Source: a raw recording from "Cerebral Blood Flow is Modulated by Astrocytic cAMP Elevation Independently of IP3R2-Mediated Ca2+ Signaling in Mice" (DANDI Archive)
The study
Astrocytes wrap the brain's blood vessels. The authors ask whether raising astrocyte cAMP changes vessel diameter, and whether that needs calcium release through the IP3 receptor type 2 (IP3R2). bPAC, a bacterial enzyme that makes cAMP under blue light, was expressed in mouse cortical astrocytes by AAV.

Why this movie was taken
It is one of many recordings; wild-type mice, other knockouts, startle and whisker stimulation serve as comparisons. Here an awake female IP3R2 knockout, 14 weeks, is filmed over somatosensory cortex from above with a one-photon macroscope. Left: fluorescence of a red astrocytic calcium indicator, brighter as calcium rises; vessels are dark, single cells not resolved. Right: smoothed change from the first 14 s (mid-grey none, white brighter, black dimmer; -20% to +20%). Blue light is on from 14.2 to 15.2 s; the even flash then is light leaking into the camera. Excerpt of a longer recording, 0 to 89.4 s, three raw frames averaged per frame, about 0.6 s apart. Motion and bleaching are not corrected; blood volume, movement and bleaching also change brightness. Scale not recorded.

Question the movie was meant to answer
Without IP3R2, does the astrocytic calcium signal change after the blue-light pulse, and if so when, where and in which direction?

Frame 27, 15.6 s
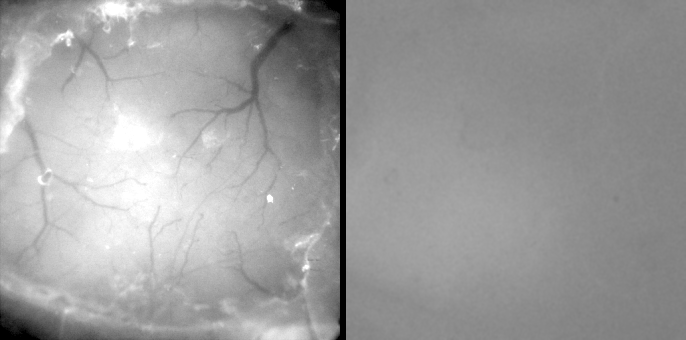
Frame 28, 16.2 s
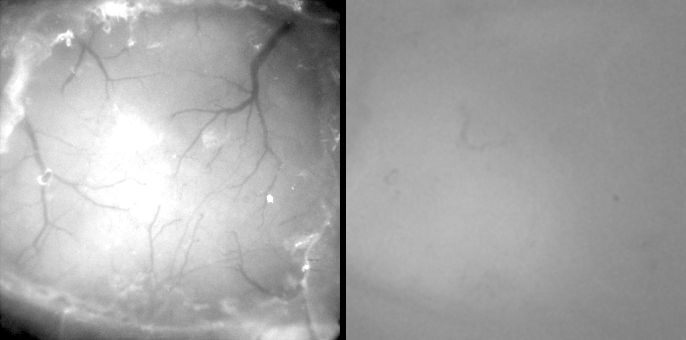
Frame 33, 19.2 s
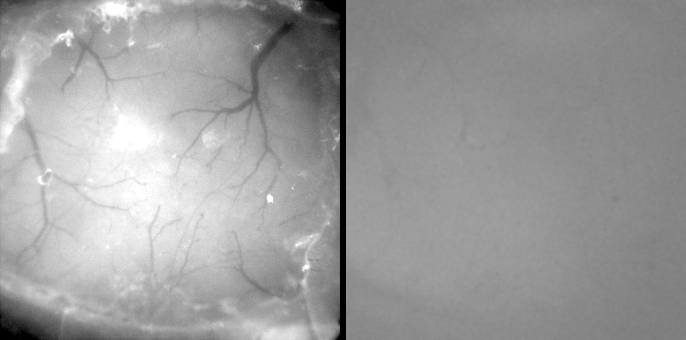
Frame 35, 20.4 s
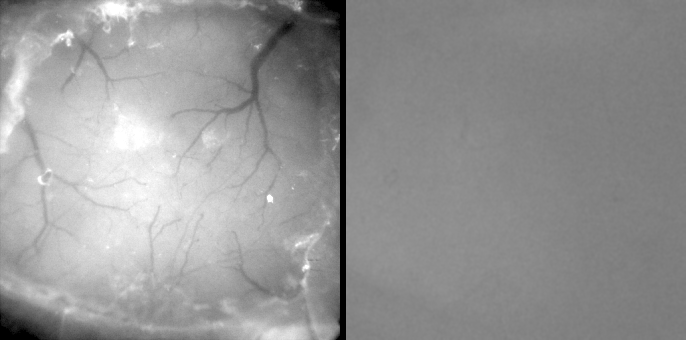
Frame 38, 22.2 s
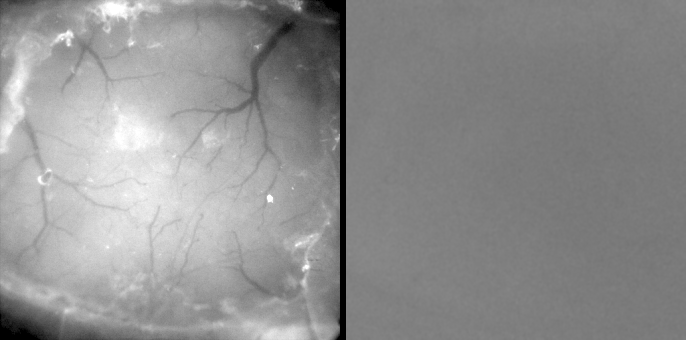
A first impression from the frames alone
A brief rise in the astrocytic calcium signal follows the blue pulse although IP3R2 is missing. Frames: after the leaked light ends, the signal is about 5% above baseline at 15.6 s, grows to about 8% at 16.2 s, holds to 17.4 s and is gone by about 22 s. Resting shifts are only 1 to 2%, and inert debris stays behind as dark marks, so leaked light and a global brightness change are poor explanations. Knowledge: IP3R2 is the main store-release channel in astrocytes, so a large fast rise is not expected from that route. Inference: cAMP may open membrane calcium entry or another store. Arousal by the light, or light-driven brightening of the red indicator, remain alternatives. The quick end is also notable, because bPAC-made cAMP probably outlasts it.

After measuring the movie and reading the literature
Brief glow after blue light without IP3R2
After a one-second blue flash meant to raise cAMP in astrocytes, a patch of cortex brightens for about five seconds in all four recordings from three mice lacking the main calcium-release channel, but the one normal mouse brightens too, and without a no-enzyme control the cause (cAMP, the light itself, or the dye) is untested.

The decisive test, a blue pulse in mice with the indicator but no bPAC, is not among the movies, so cause is untested. What is seen is firm. In this IP3R2 knockout the central-left cortex is about 5% bright at 15.6 s, 7 to 9% between 16 and 18 s, and back at its starting level by about 22 s, while the right side changes little. Sham onsets reach 1.08 against 6.04 for the real pulse, and the unsmoothed panel agrees. Drift, repeated frames and leftover light are excluded; averaging can hide the first 0.6 s but cannot create the rise.

It repeats in 4 of 4 knockout recordings, from three mice, and in the one wild type. It is therefore not special to the knockout.

Is it calcium? The best evidence is time. In 4 of 4 knockout recordings the signal grows after the light is off, by 1.3 to 1.9 times, whichever way the region is chosen; growth lasts about 2 s in two, 4 s in one, and a single frame in the second session of this mouse. The fall to half comes 4 to 6 s after the light. Photoactivated R-GECO1 relaxes with a half-life of 0.56 to 0.94 s and should be brightest at light-off. Against this, the wild type does not grow and is fitted by one exponential of half-time 2.0 s, which a dye effect would give. Growth in the knockouts occurs over nearly the whole field, and the patch follows indicator brightness. The indicator is not named, and red indicators of the mApple family brighten under blue light without calcium.

If calcium rises, cAMP need not be the driver. Awake mice may see the light; the same laboratory found vessel responses to it in control mice. Against arousal, the rise is focal, the one startle session of this mouse shows nothing comparable (stimulus times unknown), and knockout astrocytes respond weakly to locomotion. Blood also contributes: vessels darken near 18 s here but brighten near 20 s in another knockout, and the field later settles below its start. The quick end should not be read as calcium kinetics.

I judge a calcium component about 45% likely, with cAMP driving it about 20 to 25%. The nearest paper opened is the same laboratory's opto-Gq study, which used another actuator. The source paper asked this question but could not be opened, so the transient may already be plotted there.

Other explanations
1. Blue-light photoactivation of the red indicator, about 35%. For: light-locked in 5 of 5 pulse movies; follows indicator brightness; mApple-type indicators do this; the wild-type trace is a plain decay. Against: post-light growth in 4 of 4 knockout recordings, and decay slower than published. The indicator is unnamed and its in vivo relaxation unknown; blue light can also push calcium-bound R-GECO1 into a dimmer state that recovers, which could mimic early growth but less easily the 2-4 s growth.
2. Arousal or visual response to the flash, about 20% (a calcium driver, counted in the 45%). For: awake mice; the same laboratory saw arteriole dilation to cortical LED light in control mice and suggested visual sensing. Against: focal; nothing comparable in the one startle session; near-flat average astrocyte response to locomotion in IP3R2 knockouts.
3. Blood volume or vessel change alone, about 15%. For: vessels darken relative to surround by 1.04% at 18.0 s in 106 (SD 0.17); in 086 vessels brighten near 20 s, at its peak, so falling blood volume may inflate that peak; blue light alone dilates arterioles. Against: more blood should dim the signal; in 106 the rise precedes most of the vessel change.
4. Leaked light, drift, repeated frames, scaling, averaging: under 5%.

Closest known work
Nearest opened paper: PMC10487464 (passages), same laboratory: 1 s blue light on astrocytes with an opto-Gq receptor gives a calcium rise by the IP3 route, and awake control mice dilate arterioles to the LED. Same light design; different actuator, no bPAC and no knockout calcium recording in the passages read. Left as new, if the source does not already show it: a roughly 5 s rise after bPAC light in IP3R2 knockouts.
PMC12260423 (source): could not be opened.
PMC3586699 (passages): R-GECO1 photoactivated by blue light, half-life 0.56/0.94 s in purified protein; the nearest artefact, faster than here.
PMC4846379 (passages): jRGECO1a and R-CaMP2 show calcium-independent transients to blue light; jRCaMP1a does not.
PMC5290324 (passages): blue light alone dilates arterioles without raising astrocyte calcium; different preparation and dose.
PMC12293227 (passages): IP3R2 knockout astrocytes keep small sporadic calcium events; no cAMP actuator.
PMC12554215 (passages): red-light cyclase in cortical astrocytes; its synaptic potentiation survives IP3R2 loss; no astrocyte calcium imaging after light in the passages read.
PMC6981284 (passages): startle raises astrocyte calcium, not cAMP.
PMC13355343 (passages): calcium drives cAMP in olfactory-bulb astrocytes, the reverse direction.
PMC13360413 (passages): brief light gives reversible cAMP rises with a bPAC variant in cells; no astrocyte calcium in the passages read.

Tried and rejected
Leftover leak (map correlation -0.02, sharp edge); drift (at most 0.1 px); repeated frames (none); right-panel processing (left panel agrees); chance fluctuation (sham at most 1.08 versus 6.04); circular choice of region (three other choices, same result). Single-exponential decay from light-off: rejected as sole account in knockouts, clearly in 3 of 4 recordings and weakly in 108, but NOT rejected in the wild type. Locating bPAC from the patch: confounded with indicator brightness. Knockout versus wild-type comparison: one wild type, no claim. No-bPAC control: none offered. Source text: not open.

